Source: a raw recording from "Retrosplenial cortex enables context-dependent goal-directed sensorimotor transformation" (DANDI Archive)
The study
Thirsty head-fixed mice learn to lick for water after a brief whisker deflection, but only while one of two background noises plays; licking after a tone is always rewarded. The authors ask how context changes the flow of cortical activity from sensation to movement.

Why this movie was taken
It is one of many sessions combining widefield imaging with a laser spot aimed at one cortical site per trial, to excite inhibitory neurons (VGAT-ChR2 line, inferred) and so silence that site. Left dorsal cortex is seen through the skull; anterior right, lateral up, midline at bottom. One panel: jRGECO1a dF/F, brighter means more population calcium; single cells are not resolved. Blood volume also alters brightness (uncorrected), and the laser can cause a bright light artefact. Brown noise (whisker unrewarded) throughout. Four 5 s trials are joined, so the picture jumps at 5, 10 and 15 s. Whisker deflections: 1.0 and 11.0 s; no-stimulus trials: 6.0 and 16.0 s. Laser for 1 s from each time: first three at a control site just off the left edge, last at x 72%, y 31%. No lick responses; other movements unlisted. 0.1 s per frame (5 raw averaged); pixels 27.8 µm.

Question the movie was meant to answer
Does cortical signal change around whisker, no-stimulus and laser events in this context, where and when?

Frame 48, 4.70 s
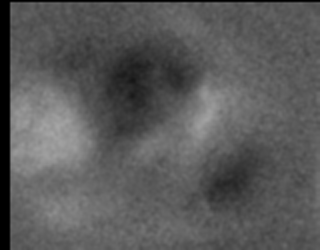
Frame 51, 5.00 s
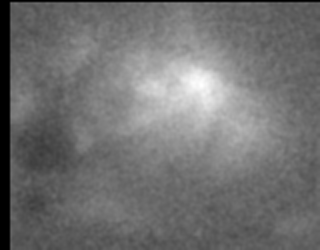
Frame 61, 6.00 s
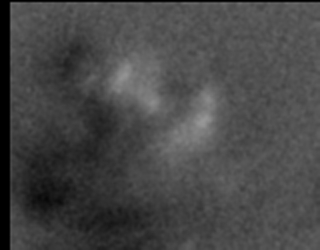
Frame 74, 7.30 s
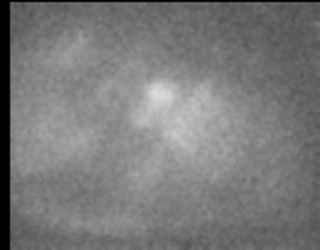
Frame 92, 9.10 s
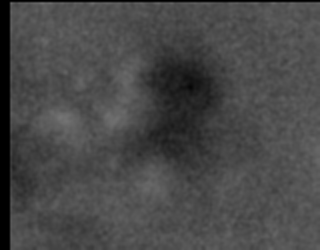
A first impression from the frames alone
Every trial ends with a lateral trough followed by a flare at nearly the same trial time. Seen across the sheets and notes: lateral cortex is depressed at 4.7, 9.6, 14.7-14.8 and 19.6 s, then a lateral population fires at 4.8, 9.7, 14.9 and 19.7 s. These flares fall 4.7-4.9 s into each 5 s trial, or 3.7-3.9 s after the stimulus time. Where later frames of the trial exist, the flare fades within 0.1-0.2 s. The notes treated the four as separate spontaneous bursts; the shared timing was not remarked. Stimulus type and laser site differ between trials, so a common late event would have to be something else: an unlisted task or hardware event, a timed whisking or mouth movement, or an edge effect if traces were filtered trial by trial (processing unknown). Troughs and flares are common in this movie, the flares differ in size and exact place, and the match was found after the fact in four trials, so chance is a real possibility.

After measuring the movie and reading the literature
End-of-trial brain flares are probably coincidental spontaneous activity
Brief bright flares over a mouse's whisker and face cortex occur near the end of 4 of 4 trials in one movie, but similar flares occur throughout it and the timing did not repeat in any of three other calcium movies, so coincidence is the likelier reading, though an event peculiar to this session is not excluded.

Does lateral sensorimotor cortex obey a hidden clock, going dark and then firing just before each 5 s trial ends? The decisive tests (all brown-noise no-lick trials of this session, recordings beyond the cut, logs and face video) could not be run here.

The flares are real: in 4 of 4 trials a rise of 2.7-7.7% dF/F occurs at 4.7-4.9 s between barrel field and face cortex, visible at frames 49, 98, 150 and 198. Optical causes are unlikely: the out-of-brain corner is steady and one tdTomato mouse rises at most 0.56% then. A loose trough-then-flare rule is also met in 4 of 4 trials, and by only 2 of 46 windows. But the dark area is clearly lateral in only 2 of 4; at 14.7 s it is medial and at 9.6 s anterior. Flare maps differ.

Such flares are common: 30 in 20 s over the wider field, 73% starting below baseline. Low level predicts a rise (r=-0.39), so a prior dip is partly selection. The trial-end window ranks first of 47, with p 0.013-0.045 after allowing any window, but 0.085-1.0 for two-frame rise, level and trough depth, and the ranking fails with two-frame windows. None of this corrects for noticing the pattern first.

Repetition is the test available. 0 of 3 other calcium movies show it, one from the same mouse: p=0.43-0.59, 3 of 12 large rises against 3.2 expected, trough-then-flare in 3 of 12. A general event present in half of trials would be caught with power 0.92. The measure found stimulus- or laser-time events in 2 of 4 calcium movies. No-lick trials elsewhere give 0 of 4, but with power only 0.54 if the event occurred in 75% of them. A session- or context-specific event therefore remains open.

Processing: dF/F uses a session-wide fifth percentile, so trial-edge filtering is unlikely. Averaging five raw frames blurs timing by up to 0.1 s, the 5 s excerpting makes trial ends salient and hides decay, and blood was not corrected.

The best explanation is ordinary spontaneous activity with a chance match (about 75%). It resembles the slow fluctuations known in quiet barrel cortex (PMC6331430); quietness is inferred, cause untested. The source paper, in the passages read, describes no late event. What would be new is only the shared time, seen in one movie.

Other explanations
1. A timed whisking/mouth movement or task/hardware event about 3.8 s after the stimulus, specific to this session or context: about 13%. For: 4 of 4 trials, first-ranked window. Against: onset varies by 0.2 s and site varies; 0 of 3 other calcium movies and 0 of 4 no-lick trials elsewhere; methods passages list nothing at that time. Not directly testable: no video or logs.
2. Trial-edge filtering: under 2%. F0 is a session-wide 5th percentile, the clip subtracts one constant per pixel, and an edge effect should recur.
3. Light, camera, blood or motion as cause of the flares: under 3%. Corner flat; tdTomato end-window rises at most 0.56 against 2.95-7.7, but that is one different mouse. Blood may contribute to slower dark areas.
4. Rebound after the laser: about 3%. It ended 2.7-2.9 s earlier; movies with the same laser timing lack the effect.
5. Interictal-like events: about 2-5%; untestable without LFP. Brief anterolateral flashes are known in some GCaMP lines, but site and size vary here.

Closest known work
Nearest, PMC6331430 (opened, passages): review of cortical states; barrel cortex in quiet wakefulness shows large low-frequency (<10 Hz; 1-5 Hz) fluctuations that shrink with whisking. Same: area, timescale, spontaneous alternation. Differs: membrane potential/LFP, and the state here is unknown. Left as new: only the shared trial time in 4 of 4 trials, which did not repeat.
PMC13313688 (opened, passages): source; same preparation, spontaneous pre-stimulus correlations, no late event found.
PMC5604087 (opened, passages): interictal-like flashes, brief and anterolateral, in some GCaMP6 lines. Differs: other indicator and lines, a distinct event cluster, LFP proof.
PMC10015011 and PMC8632658 (not opened; abstract openings only): local waves in awake mouse cortex; imaging with LFP in barrel cortex. No trial-time locking mentioned there.

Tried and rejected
All 47 three-frame windows with circular-shift nulls, four regions and seven statistics: only rise statistics in lateral regions favour trial end; after correction only one-frame rise, plus mean rise of the tight region. Window lengths 2-5 frames and leave-one-out: first for 3-5 frames, not for 2. Combined trough-then-flare rule, no-lick-only trials and a power simulation: the first supports the reader in this movie, the others argue against a general event. Seam leakage, duplicates, corner flicker: rejected. Edge filtering: rejected from methods. One repeated anatomical template: not supported. Searches on VGAT rebound and trial-timed dynamics returned no match.

